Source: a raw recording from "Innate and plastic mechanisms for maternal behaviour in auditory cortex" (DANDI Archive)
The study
The authors image calcium in excitatory or inhibitory neurons of the auditory cortex of female mice while playing tones, pup distress calls and altered calls. They ask how much of the cortex's sensitivity to pup calls is innate and how experience with pups and oxytocin shape it. Virgin females are compared before and during co-housing with a mother and litter.

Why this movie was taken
It is one of many recordings, not chosen for its content, and belongs to the baseline set from a C57BL/6 virgin female before co-housing. Pup calls morphed in tempo (changed interval between syllables) were played; the session name includes 71b, listed as a prototype call. The meaning of "4500ms" is not stated, and sound times are not stored. One grey panel shows in vivo two-photon imaging of a calcium indicator (type not recorded) in excitatory neurons; a cell brightens as calcium rises with firing. 232 frames at about 3.9 per second, 0 to 59.14 s, are an excerpt (raw frames 140-373 of 440). Each is a running mean of 3 frames (0.8 s), lightly smoothed, with fixed contrast and gamma 0.7, which blurs fast events. Motion and bleaching are uncorrected; scale unknown; the view may be rotated or mirrored.

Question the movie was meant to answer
Do excitatory cells in a pup-naive female change brightness while tempo-morphed calls are played, and if so, which cells and when?

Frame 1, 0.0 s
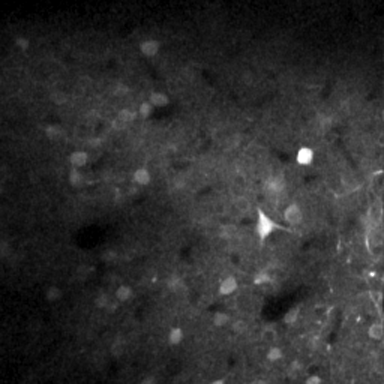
Excitatory neurons of the auditory cortex are being watched here in a living virgin mouse, through an indicator that brightens when calcium rises in the cell. In such neurons, sound-driven synaptic input that triggers spikes opens voltage-gated calcium channels. Calcium enters within milliseconds and is pumped out more slowly, so firing normally appears as a quick rise and slower decay. The experiment asks whether changing the interval between pup-call syllables alters which cells fire, before the female has had any co-housing with pups.

At the start, most labelled cell bodies are dim to moderate, scattered in a faint haze of neuropil, the mesh of fine dendrites and axons. Several cells have a paler rim around a darker centre, as expected when the indicator stays out of the nucleus. Fine neurites are resolved along one flank of the field, and the elongated dark gaps are probably blood vessels, which carry no indicator.

Two cells stand out: a compact, evenly filled one and an angular one with tapering processes, pyramidal-like in shape. They may be firing, but strong expression or an unhealthy, calcium-loaded cell would look the same. One frame gives resting brightness only; whether any cell is responding depends on change over time.

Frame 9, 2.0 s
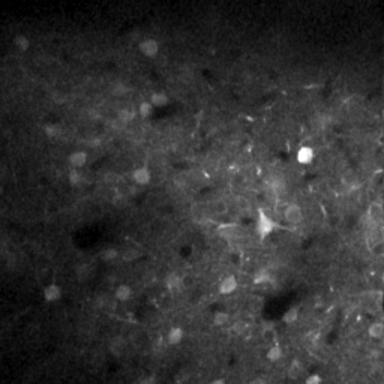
A field-wide burst of calcium is now under way in fine axons and dendrites. A few segments emerge by 0.8 s, and many more join between 1.3 and 2.0 s around the angular cell and between other cell bodies, while the neuropil haze also brightens. Structures gaining signal outnumber those losing it about fifteen to one, and steady cell bodies hold within about 2%. Refocusing should exchange one set of structures for another, so spikes or synaptic input raising calcium in thin processes explains this better.

Most cell bodies do not follow yet. The angular cell dims slightly and its ringed neighbour fades, so both are probably clearing earlier calcium. Activity in the neurites may come from parent cells outside the imaged plane, or be too weak to fill whole somata.

One isolated cell near the field's dimmer edge does join: it begins to rise at about 1.5 s, stands about three times further above its surroundings by 2.0 s, and shows a thin process. It is the clearest candidate for firing. The compact cell stays steadily bright, which could be strong expression, chronic loading or sustained activity.

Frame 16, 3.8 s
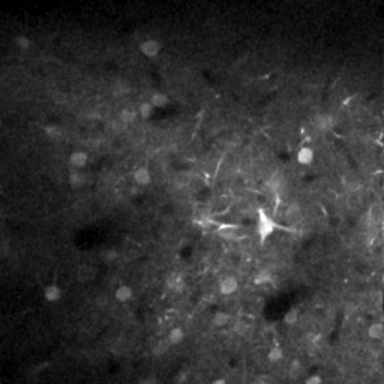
The angular neuron fires again as the burst of neurite activity reaches its height. Its soma recovers from its earlier dip mostly between 2.6 and 3.1 s and holds to 3.8 s, and its tapering, dendrite-like process brightens with it. Neurites beside it stay lit, so local synaptic drive is probably strong, although their parent cells cannot be traced.

Other cells behave differently. The isolated cell climbs to a plateau by about 2.6 to 3.1 s and gains a second thin process, which strengthens the case that it fired. The compact cell now starts a steady decline, and the ringed neighbour goes on fading almost into the neuropil; both fit calcium clearance after activity before the recording began.

The tissue may also be moving slightly in depth. Around 3 s a few otherwise steady cell bodies dim, one by about a quarter, while most hold, and some bright segments are replaced by others. A small shift of the imaged plane probably adds to that exchange of fine neurites, but it would not lift the angular soma and process together while the cells beside them decline.

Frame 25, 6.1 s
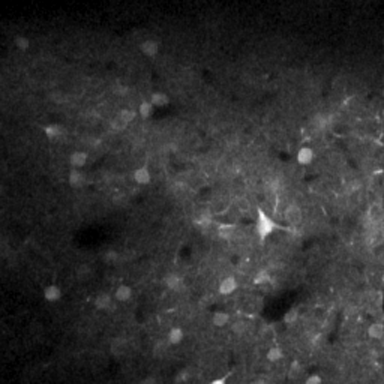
The burst ends and its neurites clear their calcium. After 4.6 s the fine processes around the angular cell fade one after another without others replacing them, and many are gone by 6.1 s, as expected when pumps restore resting calcium in thin processes. The ringed neighbour's outline is easier to pick out as the haze around it fades, but the cell itself goes on dimming. A few steady cell bodies dip near 4.6 s and recover by about 5.4 s, so a small depth shift adds to the change without explaining it. The angular soma stays bright and dims only slightly at the end.

Two cells fire on their own schedule. One on the dim flank rises about threefold above its surroundings between 3.6 and 4.6 s together with thin processes, then loses about a third of that rise by 6.1 s, a quick rise and slower decay typical of a calcium transient. Another, cut off by the field's edge, brightens sharply between 5.6 and 6.1 s together with its process. Their separate onsets, several seconds after the burst began, suggest individual firing rather than one shared signal.

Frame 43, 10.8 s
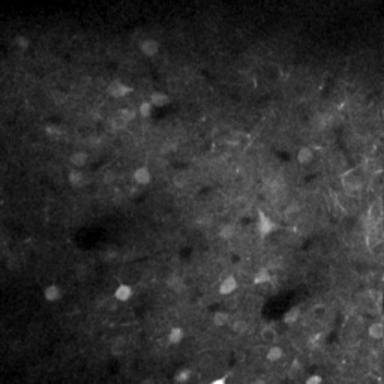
Individual excitatory neurons are probably firing at different times here, each followed by its own slow calcium clearance. One cell on the dim flank brightens abruptly between 9.2 and 10.0 s and shows a fine process, and the isolated cell beside it, which had dipped, rises again within the same second. They may share an input, or the match may be chance. Vessel gaps and other cell bodies barely change, as expected if spikes opened calcium channels. A cell near the edge flares by 7.7 s and then fades, and a tapered cell brightens by 8.4 s and stays visible.

The angular and compact cells dim over several seconds while keeping their outlines, probably as calcium is pumped out. The compact cell's steady fall, to about a third of its 6 s signal by 10.8 s, makes chronic loading unlikely. A spot at the far end of the angular cell's process peaks near 9.2 s, while the process between them fades into the background and the soma keeps dimming. A crossing axon or dendrite is therefore more likely than calcium spreading along that process.

Without sound times, none of this can be tied to calls.

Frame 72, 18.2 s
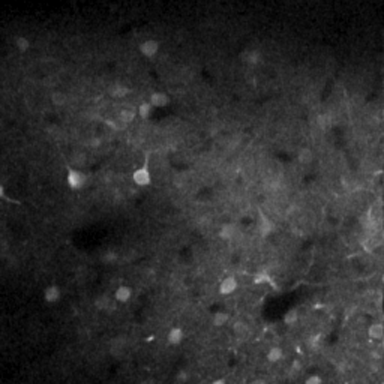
Single excitatory neurons are firing one after another, and one gives the clearest calcium transient so far. On the dim flank, a previously faint cell brightens between 13.3 and 14.3 s together with its thick process, probably the apical dendrite, and peaks near 15.6 s. By 18.2 s the dendrite has nearly faded while the soma is still bright. Thin processes have more membrane per volume, so pumps probably clear their calcium faster. A weaker glow at its base and a bright segment beside it at 12.0 s may be an earlier dendritic event or a crossing neurite.

Its neighbour dims until 15.6 s, then its process lights at 16.9 s and its soma, brightest at the rim, by 18.2 s. Another cell brightens by 13.3 s and slowly declines, while adjacent somata and vessels hold steady, which argues against refocusing. The angular cell has faded almost into the neuropil, so its earlier brightness was probably mostly calcium. Staggered timing fits sparse activity, but not a call response by itself.

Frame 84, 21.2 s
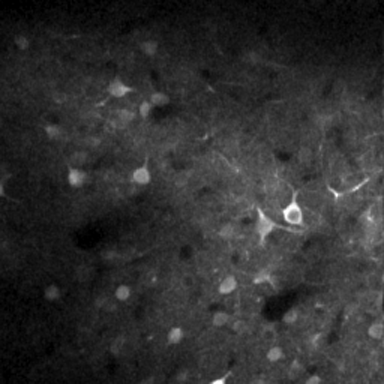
Two neighbouring pyramidal-like neurons are now firing almost together. The angular cell and its ringed neighbour both brighten mainly between 20.7 and 21.2 s, along with their processes. The neighbour shows only a faint ring at 20.7 s, then a bright rim around a dark nucleus, as calcium rises in cytoplasm that holds the indicator. Adjacent somata and the large vessel barely change, so spike-driven calcium entry is far likelier than refocusing. Shared input, a direct connection or chance could each explain the pairing.

Other cells keep their own timing. One soma lights with its processes by 19.2 s and then declines; a cell cut by the field's edge brightens and stays bright. A branched dendrite, its soma out of view, peaks around 19.7 to 20.2 s. The two flank neurons dim in place, consistent with calcium clearance.

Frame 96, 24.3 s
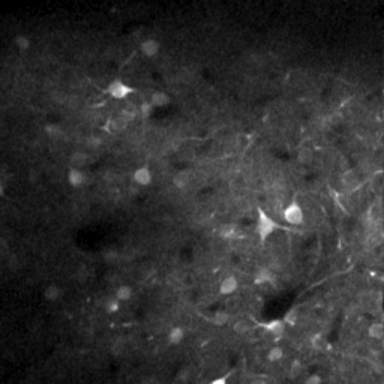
The paired neurons reach the top of their calcium rise and begin clearing it as other excitatory cells take over. Both somata and processes peak around 22.3 to 22.8 s, with a brief glow in the surrounding neuropil, then dim by 24.3 s. The ringed neighbour's apical process fades while its dark centre fills in and stays bright. The centre tops out only about half a second or less after the rim and then fades more slowly, so a little indicator in the nucleus probably follows cytoplasmic calcium closely. The rim is at the display's ceiling for much of the peak, however, which hides part of the ring, and out-of-focus cytoplasm could add to the filling.

A neuron beside the large vessel, barely visible before, emerges at 23.3 s and brightens with its processes through 24.3 s. The flank soma that had been declining since its 19.2 s event flares again between 23.3 and 23.8 s with fine dendrites, suggesting renewed firing. Adjacent somata and the vessel outline hold, so spikes explain these best. A long neurite past the vessel appears by 23.8 s; its parent cell is uncertain. This handover favours small, shifting groups over network-wide firing.

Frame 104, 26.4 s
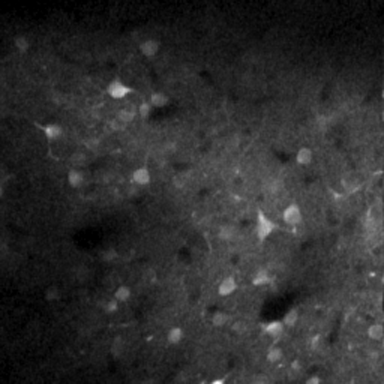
The compact cell, the brightest in the field at the start and almost invisible since about 14 s, now fires again, and a flank neuron follows about a second later. Lying just beyond the ringed neighbour, the compact cell lights as a sharp ring at 25.1 s and peaks near 25.3 s, then looks filled as its rim dims. On the dim flank, the soma that fired at about 4.6 s brightens again with two fine processes between 25.6 and 26.1 s.

The compact cell's dark centre brightens over the same half second as its rim, but less, and then holds while the rim falls. The ring therefore disappears mainly because the cytoplasm clears first, not because calcium reaches the nucleus late. In cultured hippocampal neurons the nuclear envelope causes no measurable delay to calcium (PMC1950097). Some indicator is probably inside the nucleus, although out-of-focus cytoplasm could also light the centre.

The paired neurons dim gradually. The earlier flank soma and the neuron beside the vessel lose their fine processes before their cell bodies, fitting faster clearance in thin dendrites. The long neurite past the vessel fades over the same period as that neuron's processes, so it may belong to it.

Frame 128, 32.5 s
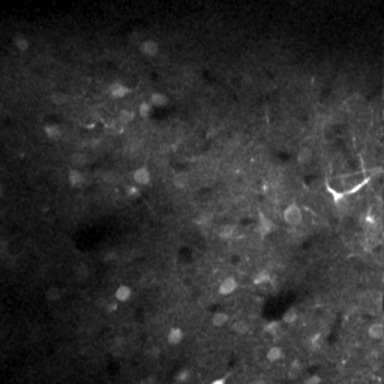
One branched dendrite now carries the strongest calcium signal in the field, while the paired neurons finish clearing theirs. The dendrite, the same one that lit around 20 s, is faint through 29.4 s, brightens at 30.5 s, is intense across its fork by 31.5 s and stays so at 32.5 s, with finer side branches showing. Nearby cell bodies and the vessel keep their outlines, so this is probably calcium entry rather than refocusing. Repeated spikes travelling back from an unseen soma, or a regenerative dendritic event, could each sustain it. A spot on a process closer to the edge brightens over the same seconds, perhaps from the same cell.

Earlier, neurites beside the angular cell light at 27.4 to 28.4 s and others follow at 29.4 to 30.5 s, without renewed brightening of its soma, so they probably belong to other neurons. A few steady cell bodies dim by 10 to 20% near 27.6 s, so a small, brief depth shift probably helped expose the first set. The angular cell fades steadily. Its ringed neighbour dims until 31.5 s, then regains a bright rim, possibly new firing. On the dim flank, one soma brightens by 30.5 s as earlier-active cells decline.

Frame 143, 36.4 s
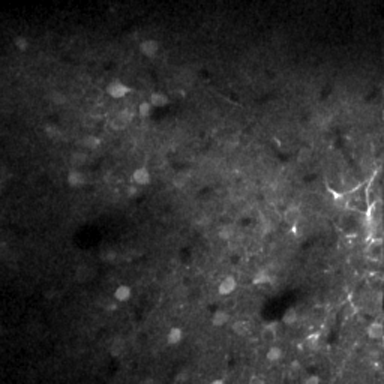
A second branched arbor near the field's edge takes over as the first dendrite clears its calcium. The forked dendrite stays bright to about 34.3 s, then thins and dims through 36.4 s. Between 35.1 and 35.8 s the new branches light abruptly with many short segments and dots along that flank, and they brighten further by 36.4 s. Such near-simultaneous onset fits one neuron's spreading dendrites cut at many points by the imaging plane, though several co-active cells or axonal boutons are possible. Nearby somata mostly hold their places, but a cell beside the large vessel now shows a darker centre, so a small depth shift may contribute.

The earlier edge spot faded before the fork and lies where the new branches run, so it probably belonged to this arbor instead. The ringed neighbour's possible new firing was brief at most: it fades steadily, with a compact bright spot appearing beside it at 35.8 s, probably a crossing process. On the dim flank, a tapered soma brightens by 36.4 s.

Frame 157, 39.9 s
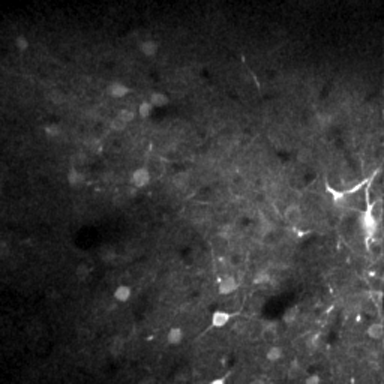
An excitatory neuron at the field's edge now sustains the strongest calcium signal, and its thick swelling lights after the branches that meet there. The swelling is a weak glow at 36.4 s, grows intense by about 38.1 s and peaks near 39.4 s; with processes leaving both ends it is probably the soma, slightly out of focus. Repeated spiking could keep it bright, with a larger volume filling more slowly than thin branches. The forked dendrite, which had been dimming, brightens again from 37.4 s and peaks alongside it, so the two may be one neuron, or neighbours sharing input. Many short segments nearer the large vessel fade or are replaced by others meanwhile, so they probably belong to other cells.

The compact spot near the angular cell fades as a second spot with a short arm lights beside it from about 37.4 s. The angular soma stays at its dimmest throughout, so both spots probably lie on another cell's neurite.

A previously dim soma near the vessel fires abruptly between 39.4 and 39.9 s: its rim and several thin processes light together while neighbouring somata hold steady. A cell cut by the field's border brightened just before it, by 39.4 s. On the dim flank, the tapered soma declines, consistent with clearance.

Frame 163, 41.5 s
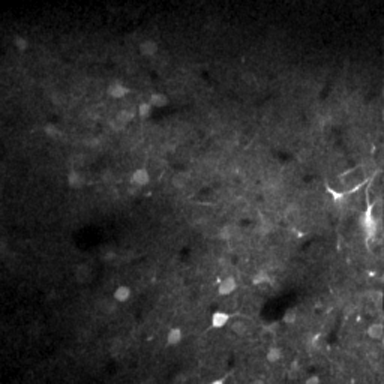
The neuron that fired beside the large vessel is already clearing calcium from its thin dendrites while its cell body stays loaded. Its soma is still a bright ring at 39.9 s and looks evenly filled by about 40.5 s, whereas its processes stay clear to about 40.5 s and then shorten and fade by 41.5 s. Rim and centre climb together within a few tenths of a second, and both are bright enough at the peak for the display to hide any ring, so this filling does not show calcium arriving late in the nucleus. Neighbouring somata and the vessel keep their shapes, so a large depth shift is unlikely.

The edge neuron is probably firing less. Its connecting branches thin and dim from about 40.7 s, while the thick swelling fades less, as expected if the larger volume clears more slowly. A short neurite beside these branches lights at 41.2 to 41.5 s; with its parent unseen, it could be a different cell.

Elsewhere, fine neurites, including the isolated one on the far side, fade without their surroundings changing, and few new cells fire, a relative lull.

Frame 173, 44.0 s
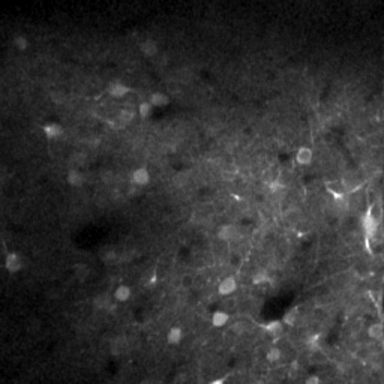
The lull ends as several excitatory neurons fire close together, after two had fired on their own. On the dim flank, a soma and its thin process brighten from 42.0 s, peak near 42.8 s and begin to decline. Over the same period, a small tapered body, perhaps the tip of a soma or a dendrite in cross-section, lights with a fine process and has nearly faded by 44.0 s.

Between 43.5 and 44.0 s the compact cell, nearly invisible since its 25 s event, lights again as a sharp ring. The cell touching the large vessel joins it, as do another cell at the far dim edge and many fine neurites. The compact and vessel cells had also fired within about a second of each other at 24 to 25 s, so they may share input, though two coincidences could be chance. Older somata and vessels hold their shapes, so calcium entry is likelier than refocusing; without sound times a call response cannot be claimed.

The edge neuron's connecting branches keep dimming, yet the process beyond its swelling brightens by 42.8 s, so renewed firing or local dendritic calcium entry is possible. Nearby, a beaded neurite, probably a spiny dendrite or varicose axon, lights by 42.8 s and weakens.

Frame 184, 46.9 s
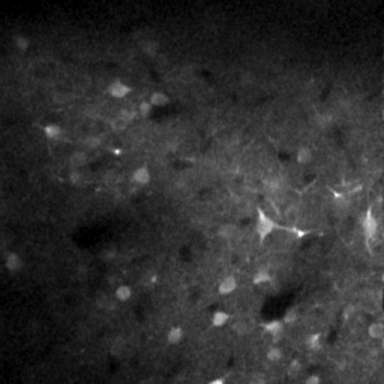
The angular cell, quiet for more than ten seconds, now fires with the group that began at 43.5 s. Its soma and several dendrites light together by 44.5 s, brighten to about 45.1 s and largely hold, while neighbouring somata and the large vessel keep their shapes, so spike-driven calcium entry is likelier than refocusing. Its former partner, the ringed neighbour, stays faint. A beaded neurite runs up to the angular soma and brightens with it, so it is probably one of this cell's spiny dendrites. It fades by 46.3 s, again faster than the soma.

At the end of the thicker process, a spot brightens late, at 46.3 to 46.9 s. The same spot with its short arm was bright at 38 to 43 s while this soma was silent, so it is probably another neuron's neurite crossing here.

Another arbor with short side branches peaks around 44.5 to 45.1 s and is mostly gone by 46.3 s. The compact cell's ring fills in and dims, and many fine neurites fade, so much of the group is now clearing calcium. The flank soma that fired at 42.8 s brightens further to about 45.6 s and declines, and an isolated spot lights there by 46.3 s, its parent cell unseen.

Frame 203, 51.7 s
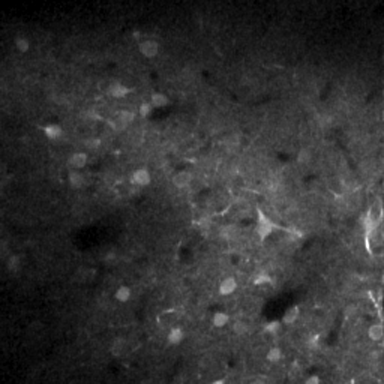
The angular neuron is clearing its calcium while activity passes to scattered dendrites. Apart from a brief peak near 48.1 s, its soma and process dim to about 50.9 s without losing shape, and the spot at the process's end weakens from 48.4 s. The plane itself shifts briefly at this point: between 47.6 and 48.6 s steady cell bodies dim by about 13%, one narrows, and all recover by about 50 s, while as many structures vanish as appear. The peak near 48.1 s and the fine neurites that come and go beside the angular cell then may therefore be refocusing rather than firing.

On the dim flank, a soma fires as a ring by 47.6 s, having begun to rise earlier, and then dims while the isolated spot fades. At the field's edge, a curved process below the swelling lights by 50.2 s and is intense from 50.9 s, although the swelling hardly brightens. Local dendritic calcium entry could do this, but so could a different neuron's neurite crossing there. A beaded, probably spiny, dendrite nearby rises over the same seconds, its soma unseen.

A fresh set of neurites appears at 51.7 s and a distant soma begins to brighten. Steady cell bodies are unchanged at that moment, which favours new calcium entry.

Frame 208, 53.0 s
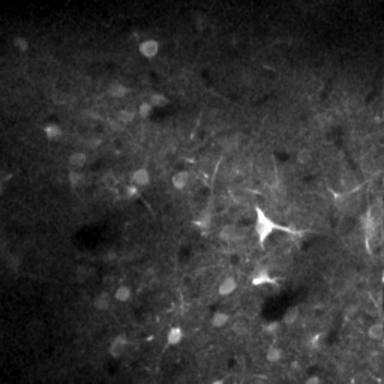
A shared burst recruits excitatory neurons across the field, and the angular neuron fires again before finishing its earlier clearance. Its soma and dendrites brighten from 52.0 s, reach about three times their 51.2 s signal by 52.5 s and hold. A cell beside the large vessel brightens over the same period with its short processes, followed by a soma on the dim flank that gains a thin process by 52.5 to 53.0 s. A distant soma and a ring-shaped cell also light from about 52.0 s; the ring is already weakening slightly by 53.0 s. A small bright body with a thin process joins near the dim-flank vessel, and a tapered cell emerges with a long, probably apical, dendrite.

At least six cell bodies rise within about a second, more than independent firing at the same rates would normally produce, so shared input to the network is likely. Steady somata hold within about 2% and far more structures brighten than fade, which favours spike-driven calcium over refocusing. The neurites at 51.7 s were probably this burst's onset. The curved edge process and nearby beaded dendrite dim meanwhile, so those cells do not join. In awake mouse auditory cortex, correlated firing also occurs spontaneously (PMC6968873), so calls need not have caused it.

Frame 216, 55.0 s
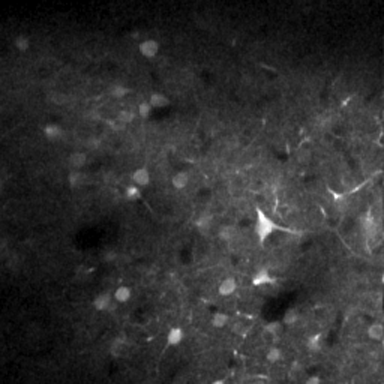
The shared burst breaks up as its members start clearing calcium at different rates, while other neurites take over. The tapered cell is quickest: its apical dendrite fades by 53.8 s and its soma sinks toward the neuropil. The angular neuron stays intense to about 54.3 s, then its thick process thins and dims while the soma remains loaded, again fitting faster clearance in thin processes. The cell beside the vessel loses its short processes similarly. The small body near the dim-flank vessel peaks later, near 53.8 s, and then declines.

The forked dendrite near the edge brightens by 53.8 s and holds, while a long curved neurite below it lights at 53.8 to 54.3 s, then fades. A small branch above the angular neuron and a beaded neurite near the vessel follow by 54.8 s. Their staggered onsets suggest separate dendrites or axons, parents unseen. On the dim flank, one soma brightens gradually. Established somata hold within about 3% and vessels keep their places, favouring calcium changes over a depth shift.

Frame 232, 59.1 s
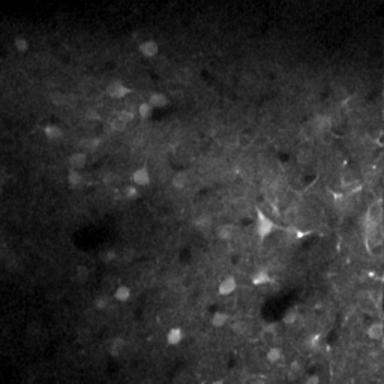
The shared burst is ending: the angular neuron clears calcium slowly, its soma and thick process dimming without losing shape. The forked dendrite fades too, and on the dim flank a soma loses its thin process by 55.8 s, well before its body dims, again fitting faster clearance in thin processes.

Against this decline, the spot with a short arm at the far end of the angular neuron's process lights by 57.9 s and holds. It has now been bright three times, at 38 to 43 s with this soma silent and at about 47 and 58 s with the soma dimming. It keeps its own timing, so it is probably a crossing neurite from another cell rather than calcium retained at a branch point. The fork gains a parallel branch by 57.9 to 58.4 s and the edge structure becomes a clearer oval outline by 59.1 s. Steady cell bodies hold within about 3%, so at most a slight depth shift contributes.

A tapered flank soma, active several times before, begins to brighten at 59.1 s, possibly firing. Over the recording, excitatory cells in this pup-naive female were active sparsely and sometimes together; without sound times, whether calls drove them remains open.

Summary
Excitatory cortical neurons mostly fire sparsely here: spikes probably open calcium channels, the indicator brightens within about a second, and pumps clear calcium over several seconds. Thin processes usually dim before cell bodies. The angular and compact cells begin loaded (0.0 s). A field-wide burst in fine neurites follows at 1.3 to 3.1 s, joined by an isolated flank cell and the angular cell, and has largely cleared by 6.1 s. The angular cell then fades almost into the neuropil by 18.2 s. Two flank cells are active around 14 to 18 s. The angular cell and its ringed neighbour rise together at 20.7 to 21.2 s, and other cells follow one by one. A forked dendrite dominates at 31.5 to 34.3 s, then an edge neuron from about 35 s, with the fork brightening again beside it. A group is active at 43.5 to 45.1 s. At 51.7 to 53.0 s at least six cell bodies and many neurites join within about a second, more than independent firing at the same rates would normally give.

The same cells recur. The compact cell is bright at 0.0 s and fires again near 25 and 44 s; the angular cell is active at the start and from about 2.6, 20.7, 44.5 and 52.0 s. The field does not drift sideways by more than a pixel, but small depth shifts occur, clearest at 47.6 to 48.6 s and weaker near 3 to 5 and 27 s. They exchange some fine neurites without explaining the main events.

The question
The movie answers this partly. Excitatory cells in this pup-naive female do change brightness. The clearest are the angular cell (bright at 0.0 s, faint at 18.2 s, bright again from 20.7, 44.5 and 52.0 s), its ringed neighbour (20.7 to 21.2 s), the compact cell (25 and 44 s), a flank soma with its process (13.3 to 18.2 s), a cell beside the large vessel (39.4 to 39.9 s), and the forked dendrite (30.5 to 34.3 s). Steady neighbouring somata and vessels support calcium as the cause. Whether tempo-morphed calls drove any of it is not answered: sound times are missing, correlated firing also occurs spontaneously in awake mouse auditory cortex (PMC6968873), and averaging blurs onsets.

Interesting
First, the angular neuron activates repeatedly with different partners: its ringed neighbour joins at 21.2 s but stays faint at 44.5 and 52.0 s. The compact cell and a cell touching the large vessel rise within about a second of each other at both 24 to 25 and 44 s. This could mean changing inputs rather than fixed pairs. I am fairly sure of the reactivations, not of their cause, and two coincidences could be chance; repeated trials with sound times and silent controls would test it.

Second, several somata brighten as rings and then look filled (21.2 to 24.3, 25.1 to 26.4 and 39.9 to 40.5 s). In the compact cell the centre rises with the rim and then holds while the rim dims, so the cytoplasm probably clears first; late entry into the nucleus is not shown. In the other two the rim reaches the display's ceiling, and out-of-focus cytoplasm could contribute. Confidence is moderate; fast volume imaging with a nuclear marker would decide.

Third, a spot at the end of the angular cell's process is bright at 38 to 43, near 47 and from 57.9 s. The first time the angular soma is silent, so the spot is probably a crossing neurite of another neuron. Confidence is fairly high; reconstructing both cells would confirm it.

